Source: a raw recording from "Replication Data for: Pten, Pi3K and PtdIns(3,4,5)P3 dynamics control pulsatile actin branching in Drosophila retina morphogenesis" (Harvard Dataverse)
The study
The authors film living Drosophila retinas (pupal, inferred) with reporters of junctions, F-actin, myosin II, Abi, the lipid PIP3, Rac1, Pi3K and Pten. They compare wild-type eyes with eyes in which Pten, Pi3K or Rac is altered. Pi3K makes PIP3 and Pten removes it.

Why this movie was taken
It is one of several F-actin recordings of eyes mutant for the pten3 allele (EGUF method), collected alongside wild-type and Rac1 Rac2 mutant eyes with the same reporter. It was not selected for any event and may be uneventful. Grey is Utrophin::GFP, which labels F-actin. It is a single panel, a face-on view of many ommatidia. In general, each ommatidium has four cone cells inside two primary pigment cells, surrounded by lattice cells and bristles; nothing is labelled in the frames. There are 60 frames, 60.0 s apart, 0 to 59.0 min (acquisition frames 1-60); exact age is not recorded. Scale is given as 0.106 µm per pixel, but the copy is downscaled. No stimulus is recorded. Frames are smoothed z projections, so depth is lost; focus drift, bleaching or stage or animal movement can change the visible area and brightness. Brightness cannot be compared between movies.

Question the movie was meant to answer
How is F-actin distributed in a pten3 mutant retina, and does it change over about an hour?

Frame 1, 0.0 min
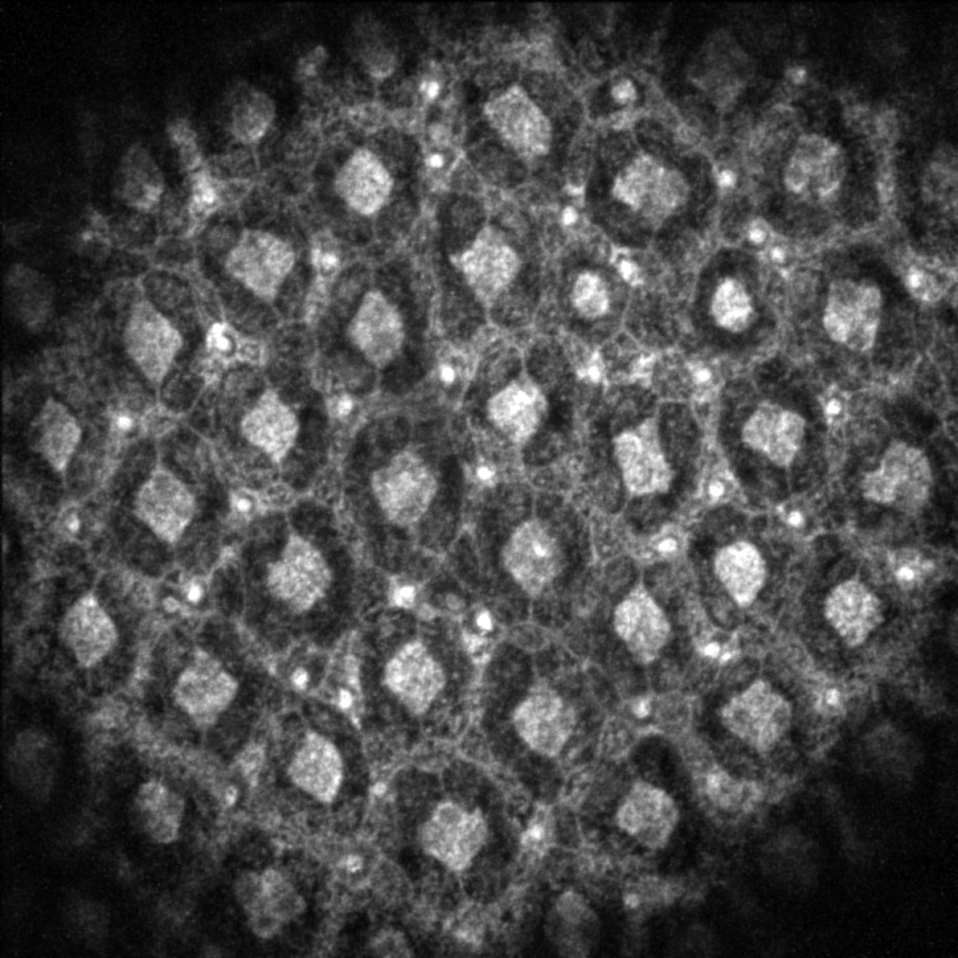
The pupal retina is an epithelial sheet of repeating ommatidia, and Utrophin::GFP shows where its cells hold F-actin. At each ommatidium's centre, the four cone cells carry a dense, grainy actin patch, often diamond-shaped, probably a mesh beneath their apical surfaces. The two primary pigment cells wrapping them are actin-poor by comparison; fine lines running from the cone cluster's opposite tips are probably the contacts where they meet. Lattice cells fill the spaces between ommatidia with a diffuse meshwork and thin cortical lines, and the compact, very bright spots among them are probably bristle cells.

In other eye studies, actomyosin contraction and protrusive, branched actin together shape these contacts. PIP3, made by Pi3K, can promote Rac and WAVE-complex (Abi) activity and so Arp2/3-driven branching. Without normal Pten function, PIP3 should persist, so the movie asks whether actin becomes misplaced or unstable.

The basic cell pattern is in place, but it is uneven: some cone clusters are small and rounded, others notched or broad, and the lattice varies in width. The mutation could cause this, but so could age or tissue tilt across the curved eye. One frame cannot reveal whether junctions are pulsing or actin is turning over.

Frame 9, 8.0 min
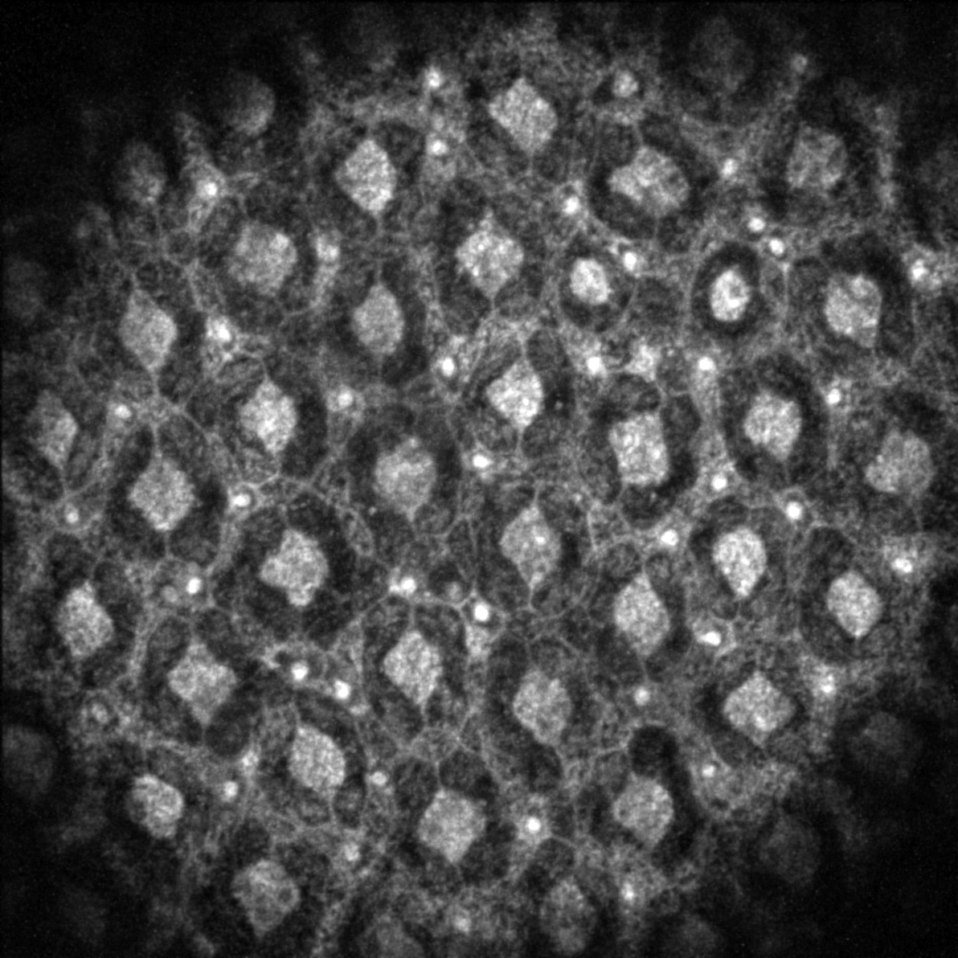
The cone cells are reshaping their shared boundary with the primary pigment cells over minutes, while the ommatidial pattern holds and no cell visibly swaps neighbours. Right of centre, one cone cluster's actin patch goes from skewed, with a drawn-out corner, to a blocky rectangle by about 5 min. Its neighbour passes from broad and notched to squarer, then pointed, then rounder. Another, near the centre, gains more tapered tips. Nearby clusters change differently, so whole-tissue drift alone does not explain this, though local tilt or focus could contribute.

Probably the balance of actomyosin pulling and branched-actin pushing shifts from contact to contact; Utrophin reports F-actin, not force or PIP3, so pten3's role stays open. Some of the irregularity noted at the start is therefore transient, but the two small clusters remain small, at about half the usual patch area, a more lasting difference; the right-hand one is a tall oval rather than round.

In the lattice below these two, F-actin gathers at a junction between two presumed bristle cells: a loose, shifting patch becomes a denser one by 8 min, about a third brighter against its surroundings while the central field keeps its brightness. Local actin assembly or contraction probably draws it together, though a small local depth change is possible. Cone actin stays dense and grainy and the presumed bristle spots persist.

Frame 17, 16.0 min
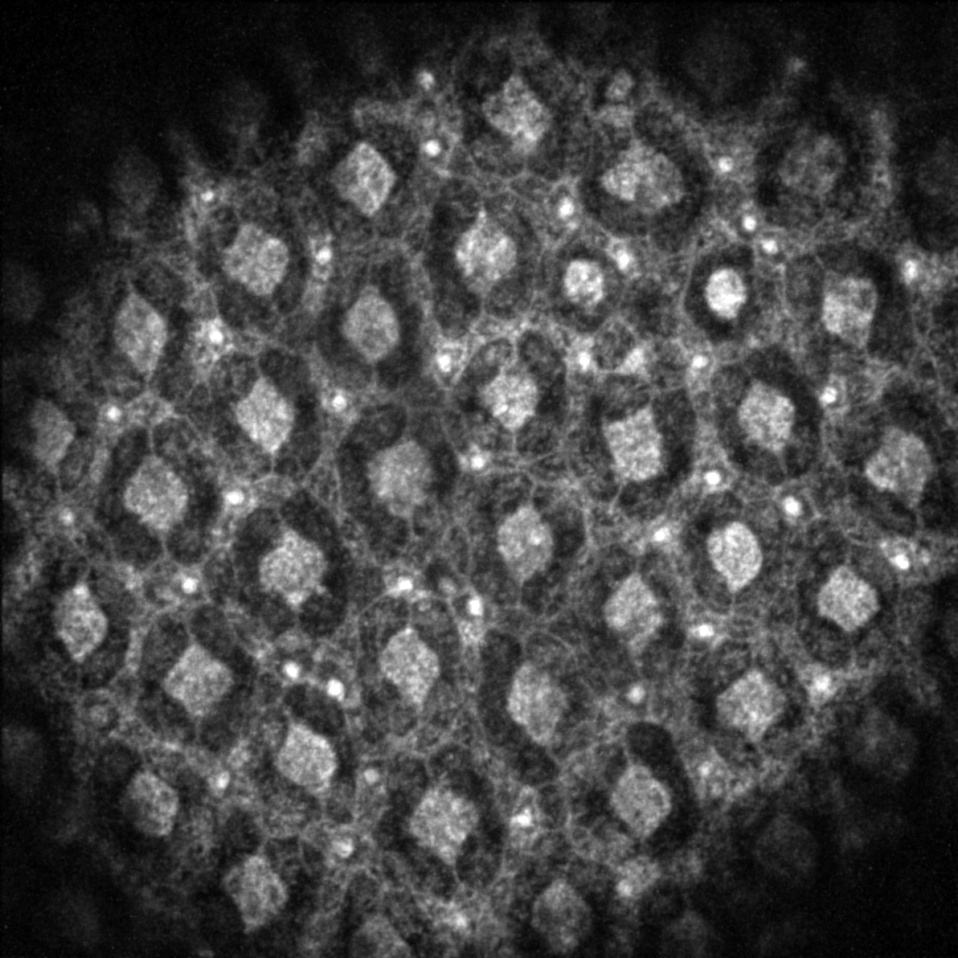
The cone-pigment boundaries keep reshaping, and at least one reverses, which looks more like fluctuation than steady remodelling. Right of centre, the blocky cone cluster shortens into a squat square by about 11-13 min, then lengthens again by 15 min and ends with a drawn-out upper corner, while its area hardly changes. Its right-hand neighbour, rounded and notched at 8 min, becomes a fuller diamond, while two lobed clusters toward the lower left begin to fill out their indentations. Another near the centre loses its sharp upper tip. This lack of synchrony favours local control of each contact: probably contraction relaxes or branched actin pushes outward at some edges while others shorten, though F-actin alone cannot tell these apart.

The two small clusters stay small, but the right-hand one also changes shape, lengthening to about one and a half times its width at 11 min and then rounding. The lattice actin patch below them reaches its full density by about 10 min and keeps it as a compact wedge, so the earlier gathering of actin there was not a brief flicker. Cone actin remains dense, and I see no clear neighbour exchange. Dimming of the outermost ommatidia at the upper left probably reflects focus or tilt rather than actin loss.

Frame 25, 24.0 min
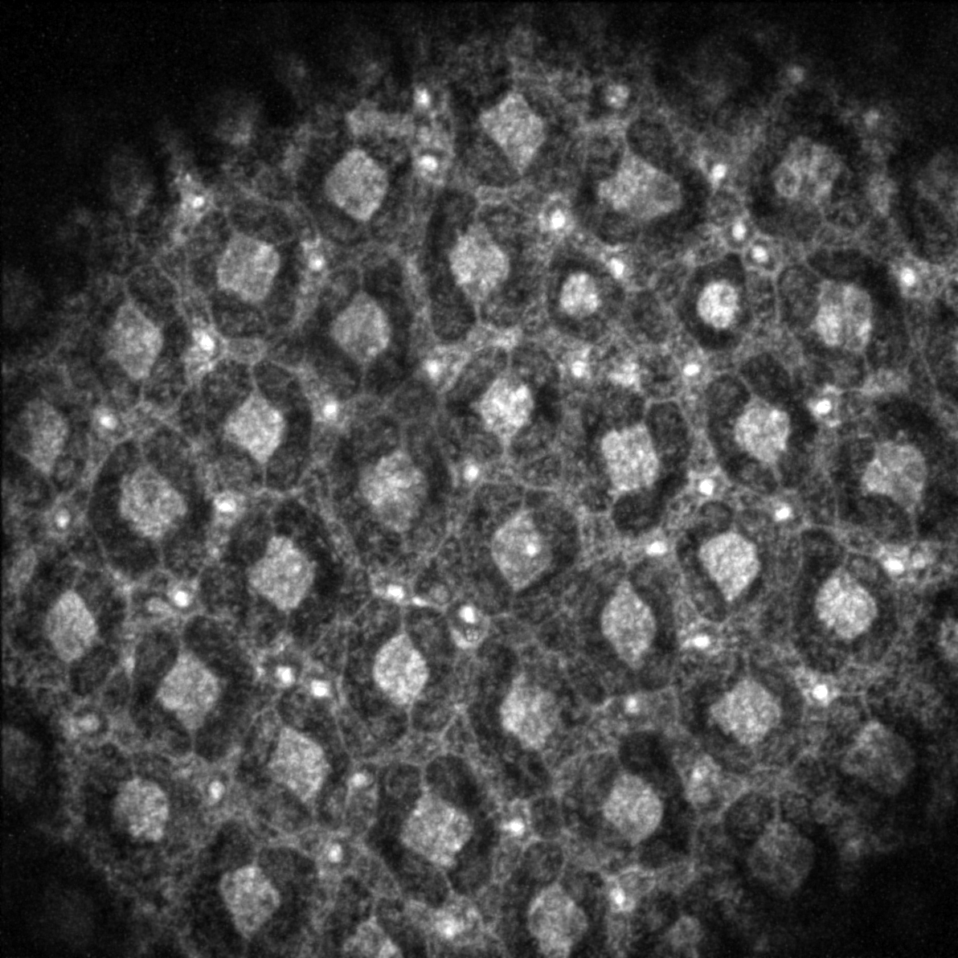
The cone cells continue to reshape their border with the primary pigment cells without settling into one form, supporting fluctuation over steady remodelling. The blocky cluster right of centre loses its drawn-out upper corner, turns squarer by about 21 min, and ends with a small tail at its lower corner. Its right-hand neighbour rounds up by 17 min, then narrows to a more tapered diamond. The notched cluster left of centre fills out into a diamond. Local contraction, relaxation and branched-actin pushing probably trade off at each contact.

The lattice patch below the two small clusters keeps its actin. It looks more spread at 19 and 24 min and more compact in between, but its density varies no more than that of the steady bristle spots nearby, so this is not good evidence for assembly and dispersal. The first loosening also falls in the minute when ommatidia all round the rim brighten by a quarter to two-thirds while the centre stays level, a step in focal depth between 18 and 19 min rather than new actin.

The small clusters stay small, the right-hand one now nearly round, and I see no clear neighbour exchange.

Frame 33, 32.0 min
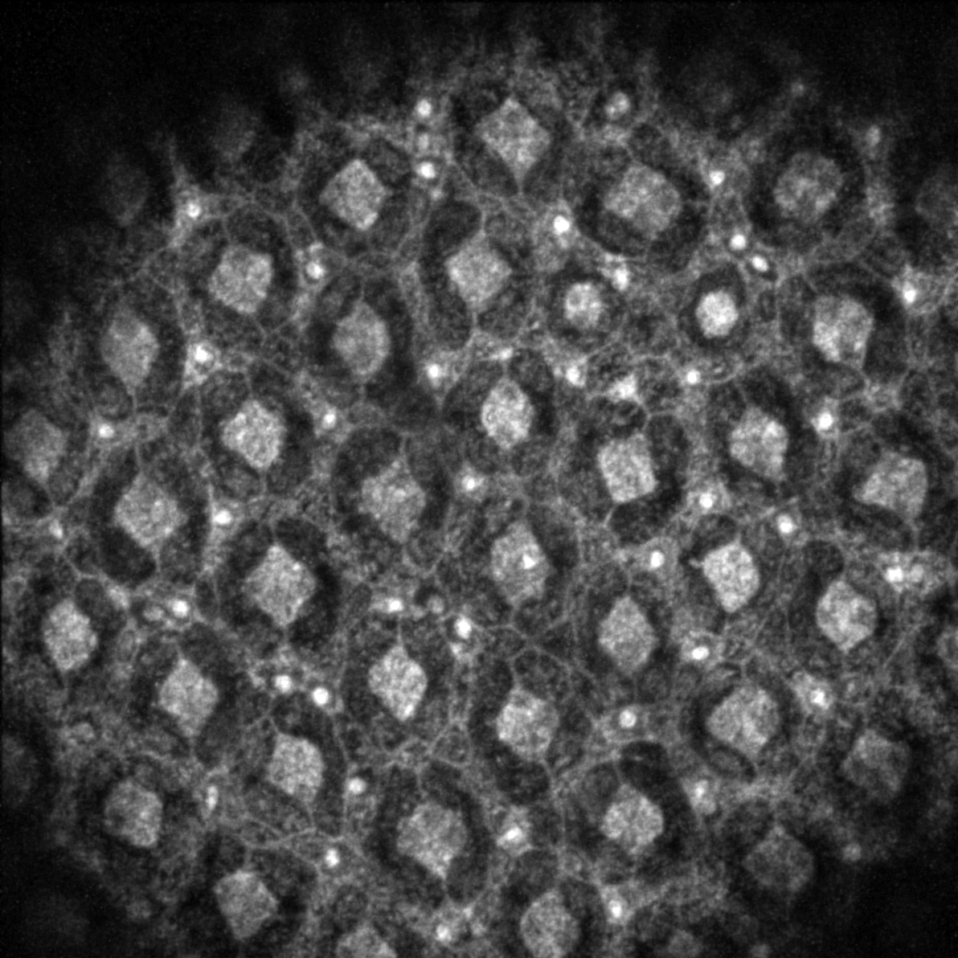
The cone cells keep adjusting their border with the primary pigment cells, each cluster on its own course. The blocky cluster right of centre stays broadly square but shifts its corners, while its right-hand neighbour fills out by about 31 min and has a drawn-out lower corner at 32 min. The cluster below them puts out a thin spike at its upper-left edge at 25 min, rounds up by 27-28 min, turns diamond-shaped, and shows a spike at the same edge again at 32 min, perhaps a pinched contact or a small protrusion that recurs there. Near the right margin, a notched cluster fills out. This still fits local, reversible shifts between contraction and branched-actin pushing.

Actin also gathers inside the cone cells, not only at their border: left of centre, a bar of denser F-actin stands out in the middle of one cluster from about 26 min and is brightest at 30-31 min. It could be a medial actin pulse; in other fly eye work cone cells carry pulsatile apical-medial myosin meshworks [PMC8180261], but myosin was not imaged here.

The lattice actin patch below the two small clusters is compact again from 25 min and stays a small triangle with thin cortical lines meeting it, so it marks a persistent site. The small clusters stay small, and no neighbour exchange is evident.

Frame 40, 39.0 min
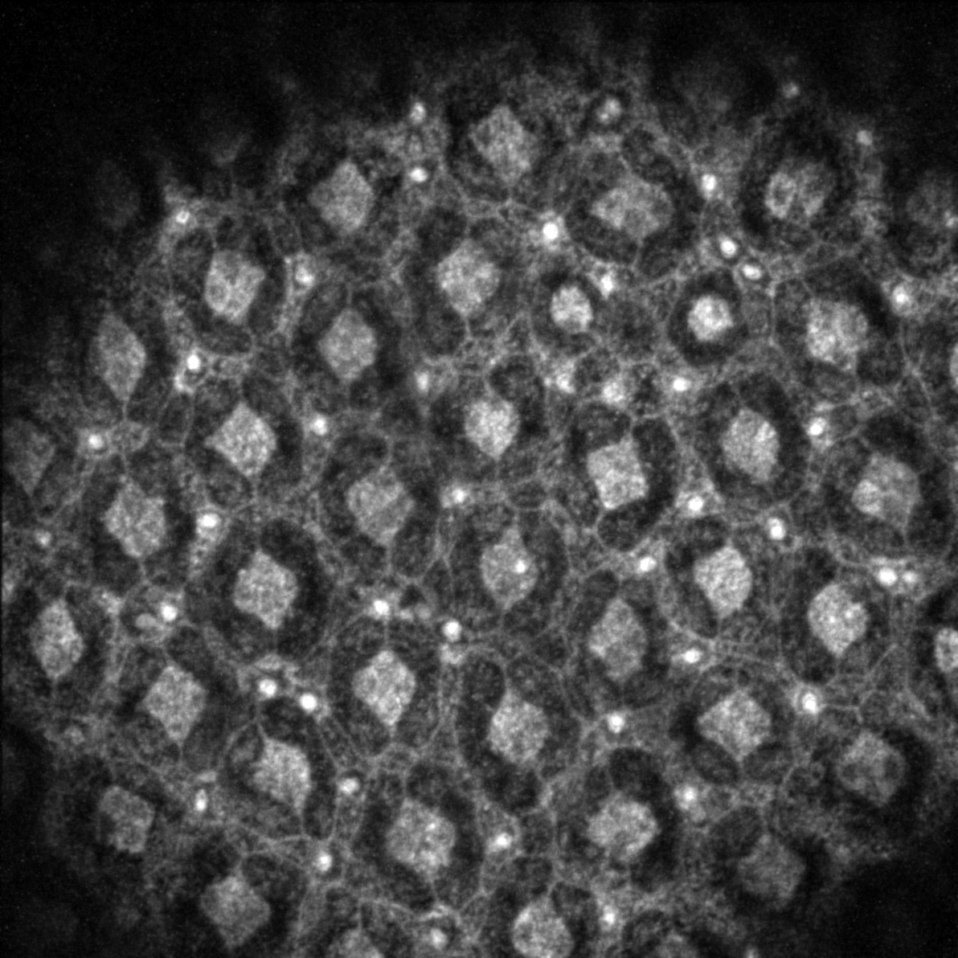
The cone cells keep exchanging ground with the primary pigment cells, and the features seen at 32 min prove short-lived. The thin spike on the cluster below the blocky pair is gone by 33 min, so it was a transient pinch or protrusion rather than a lasting defect. The blocky cluster's right-hand neighbour loses its drawn-out lower corner, contracts slightly to 34 min, then refills into a taller oval by 39 min. Left of centre, one cluster changes from a rounded block to a diamond and by 39 min draws out its left corner, while an elongated cluster nearer the centre rounds up by about 38 min. Such opposite changes in nearby ommatidia still point to local switching between contraction and branched-actin pushing.

The same right-hand neighbour also gathers F-actin inside its patch: a bright streak near its upper-right edge peaks at 36-38 min and has faded by 39 min. A burst of actin assembly or a brief contraction would fit its few-minute life.

The lattice patch below the two small clusters varies a little in outline but stays dense. The small clusters remain small; the right-hand one, almost circular at 37-38 min, pushes out a corner at 39 min. Cone actin stays dense, with no clear neighbour exchange, so local fluctuation coexists with a stable cell pattern.

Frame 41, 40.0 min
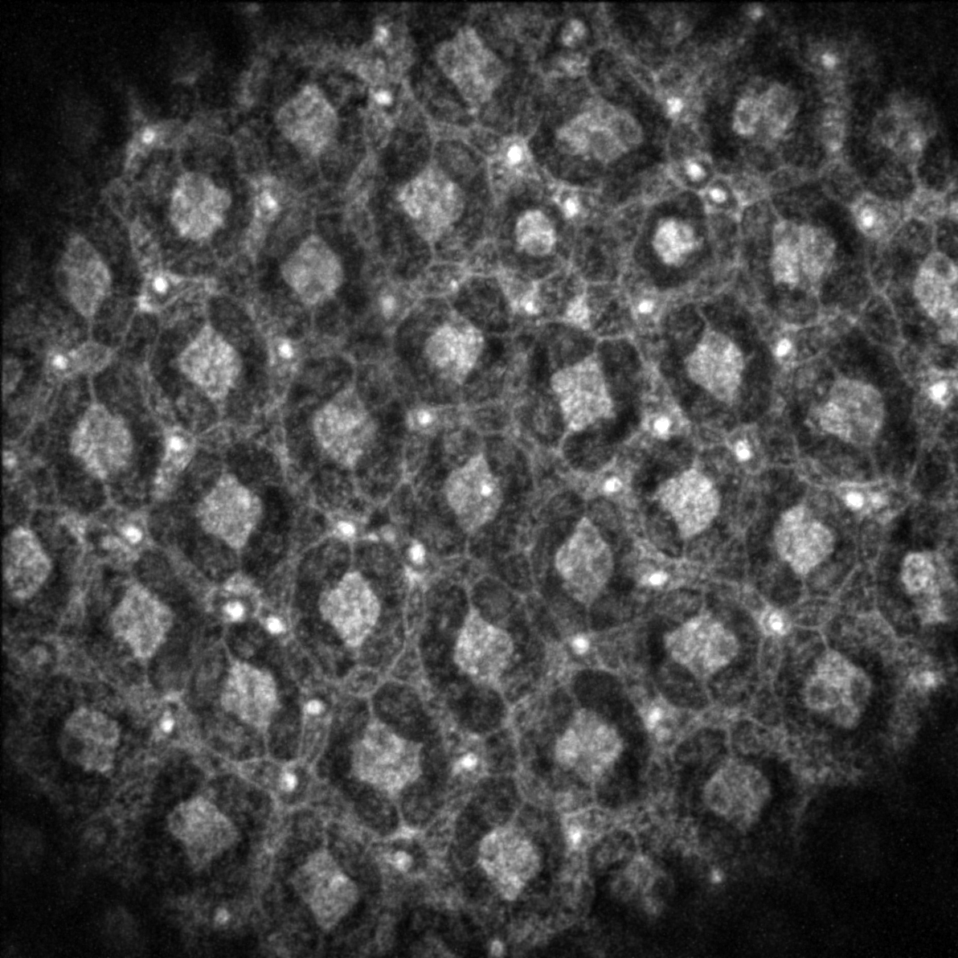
The retinal sheet moves as one piece between these two frames. Cone clusters, lattice junctions and presumed bristle spots all shift by nearly the same amount, about two-thirds of an ommatidial spacing, and keep their neighbours, so the animal or stage moved, or the field was re-centred; this is not tissue flow or cell rearrangement. Ommatidia newly visible along the lower edge simply entered the view.

Once that shift is discounted, the cone cells change little. The blocky cluster keeps its square form, its tall right-hand neighbour becomes more angular, and the cluster below them gains sharper corners. The two small clusters remain small and dense, and the right-hand one still carries the small corner it pushed out a minute earlier.

The lattice patch beneath them keeps its density and looks a little more triangular. Neither the sharpness of the surrounding lattice nor the brightness of the central field changes noticeably, so the jump was mainly sideways and says nothing either way about actin assembly.

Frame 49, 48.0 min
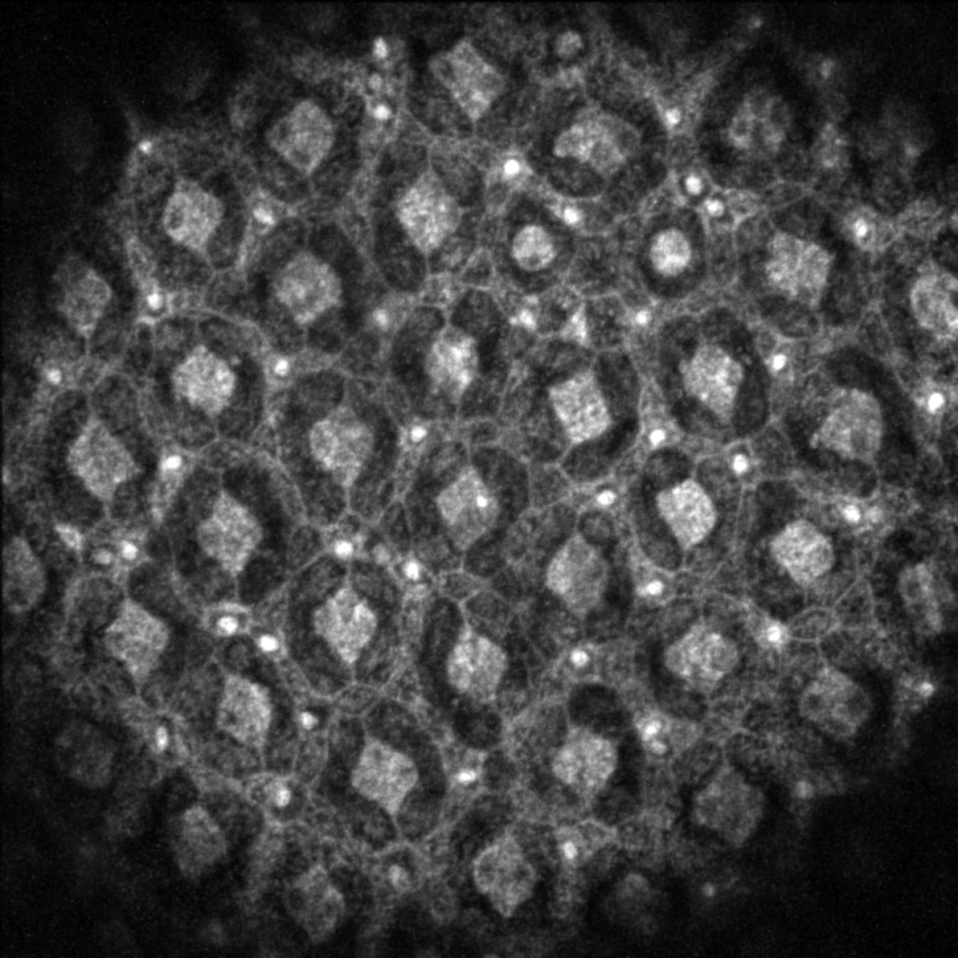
The cone cells keep remodelling their border with the primary pigment cells in a local, uncoordinated way. Near the centre, the tall, narrow cone diamond broadens and loses its drawn-out tips, while the pointed cluster to its upper right becomes smoother and more compact. Left of centre, a diamond becomes almost as wide as it is tall by 46-48 min. Shortening in some clusters while others lengthen still suggests that contractile and protrusive forces shift contact by contact.

Inside one central cone cluster, a bright F-actin spot keeps its place while the surrounding patch changes shape. It probably marks a stable, locally dense actin structure, though Utrophin cannot identify it. In the cluster above it, a broader bright focus appears from about 41 min, so actin also gathers inside cone patches over minutes. Toward the lower left, a round actin-poor hole opens in one cone cluster from about 43 min. This could be local actin loss, but that edge of the field dims at the same time, so the imaged slab leaving a domed cone apex is more likely.

The right-hand small cluster keeps its pushed-out corner to 42 min and is round again from 43 min. The lattice patch below stays compact and triangular. No neighbour exchange is evident. Ommatidia at the upper right and lower edge dim together, more likely from focus or tilt than actin loss.

